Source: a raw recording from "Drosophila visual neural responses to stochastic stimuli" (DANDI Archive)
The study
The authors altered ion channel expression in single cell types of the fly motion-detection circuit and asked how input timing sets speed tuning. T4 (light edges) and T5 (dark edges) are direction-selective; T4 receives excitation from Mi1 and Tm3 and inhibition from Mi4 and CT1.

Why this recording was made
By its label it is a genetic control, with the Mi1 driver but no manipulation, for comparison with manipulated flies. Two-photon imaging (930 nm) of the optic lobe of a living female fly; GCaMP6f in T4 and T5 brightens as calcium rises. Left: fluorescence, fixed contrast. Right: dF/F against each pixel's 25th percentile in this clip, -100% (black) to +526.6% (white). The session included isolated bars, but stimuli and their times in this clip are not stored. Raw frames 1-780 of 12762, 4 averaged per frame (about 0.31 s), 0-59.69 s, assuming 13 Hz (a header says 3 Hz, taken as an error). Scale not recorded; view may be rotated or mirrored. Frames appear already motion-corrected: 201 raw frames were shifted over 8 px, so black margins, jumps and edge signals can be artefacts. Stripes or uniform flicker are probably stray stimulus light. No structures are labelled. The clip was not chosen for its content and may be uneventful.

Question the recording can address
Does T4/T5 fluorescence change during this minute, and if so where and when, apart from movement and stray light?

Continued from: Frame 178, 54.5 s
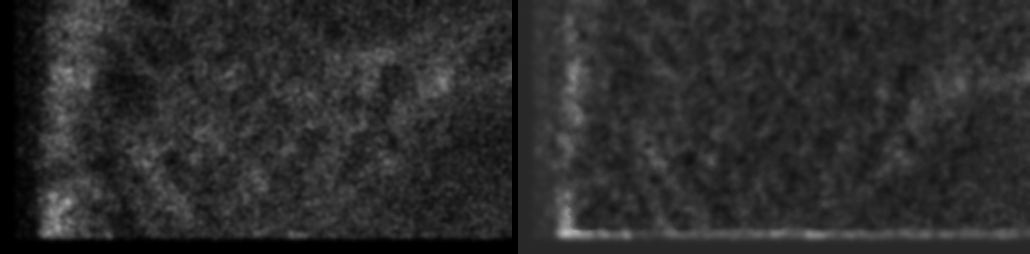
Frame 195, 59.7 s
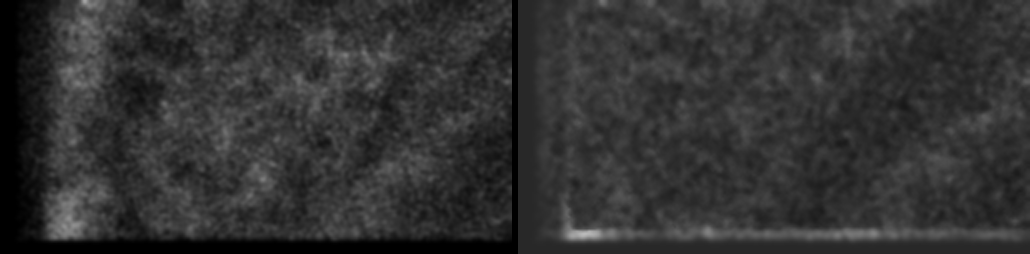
T4/T5 neurites respond weakly again near the end of the clip, from about 58 s. An oblique band on the far side strengthens from 57.8 s, and by 58.5-59.1 s strands beside the marginal band and a patch in the upper mid-tissue brighten as well, softening by 59.7 s. The pattern closely resembles the weak response at 9.5-10.8 s, and four of five other flies also brighten near 58 s, so calcium entry evoked by a similar stimulus is more likely than a depth shift. Earlier, a small branched spot on the strands beside the marginal band brightens at 55.4 s and is gone by 56.3 s. It coincides with a large brain shift, while the population as a whole does not brighten, so it is uncertain.

Over the minute, T4/T5 fluorescence changes strongly in four sweeps that coincide with those in other flies: outward at 12-13 s and 24-26 s, inward at 33-36 s and 45.5-48 s. Retinotopic visual responses explain these best, with brain movement adding distortion. Because the stimuli are not stored, their contrast, direction and speed, and hence speed tuning, remain unknown.

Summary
T4 and T5 neurons compute motion direction: T4 compares Mi1 and Tm3 excitation with Mi4 and CT1 inhibition, while T5 handles dark edges. When depolarized, they admit calcium, which GCaMP6f reports with a short lag. This fly is a control, so normal Mi1 timing is expected, though the clip cannot test that.

The population is dim at first, then lights up in four main sweeps. At 12-13.5 s activity passes from the marginal band outward along the oblique bundle; at 24-26 s it again moves outward, starting in a branching network beside the band; at 33-36 s it runs inward from the far side to the marginal band; at 45.5-48 s it runs inward again. Each crosses much of the tissue in about 1.5 to 3 s. Weaker responses occur at 9.5-11 s and about 58-59.5 s, and a small row flickers at 3.7 s. Between sweeps most neurites are near rest, apart from beads that stay bright in place from 37 to 41 s. The brain also moves, often during the sweeps.

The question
Yes. T4/T5 fluorescence changes in ordered sweeps across the tissue, and calcium is the best explanation. Five other flies from similar sessions, one of them a CT1 channel knockdown, show sweeps at nearly the same times and in the same directions. Two of those flies needed no large motion correction, so movement cannot be the general cause. In this fly the resting pattern near the marginal band persists during much of the first and third sweeps, and large shifts at 5.2, 16.9 and 55.4 s bring no surge. Confinement to part of the tissue argues against stray light. Movement still distorts shapes and dF/F at the margins. The 3.7 s row is probably real but not shared, and the 37-41 s beads could be calcium or focus. The shared timing points to a visual stimulus, but its contrast, direction and speed are not stored, so speed tuning cannot be read.

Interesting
1. The marginal band responds in the sweeps at 12 and 33-36 s but not at 24 s or, when back in view, at 47-48 s, and a matching region in other flies does the same. The first and third stimuli may differ from the others in contrast, and the band may hold a T4 or T5 compartment driven by one polarity. Confidence is high for the pattern and low for the cause. Light and dark bars shown separately, with T4 and T5 labelled separately, would test it.

2. The brain often moves during the responses, although it also moves at quiet times. The fly may react to the stimulus by struggling or contracting muscles; that is a guess. Filming the fly during imaging, with a calcium-insensitive red label in T4/T5, would separate movement from calcium.

3. One row of beads appears at nearly the same site at 18.2 and 37-41 s and does not travel. It dims at 41.2-41.5 s while the brain is still displaced. It could be a few terminals with sustained calcium or neurites held in focus; confidence is moderate that they are the same neurites and low for activity. Repeated identical stimuli with volumetric imaging would help.

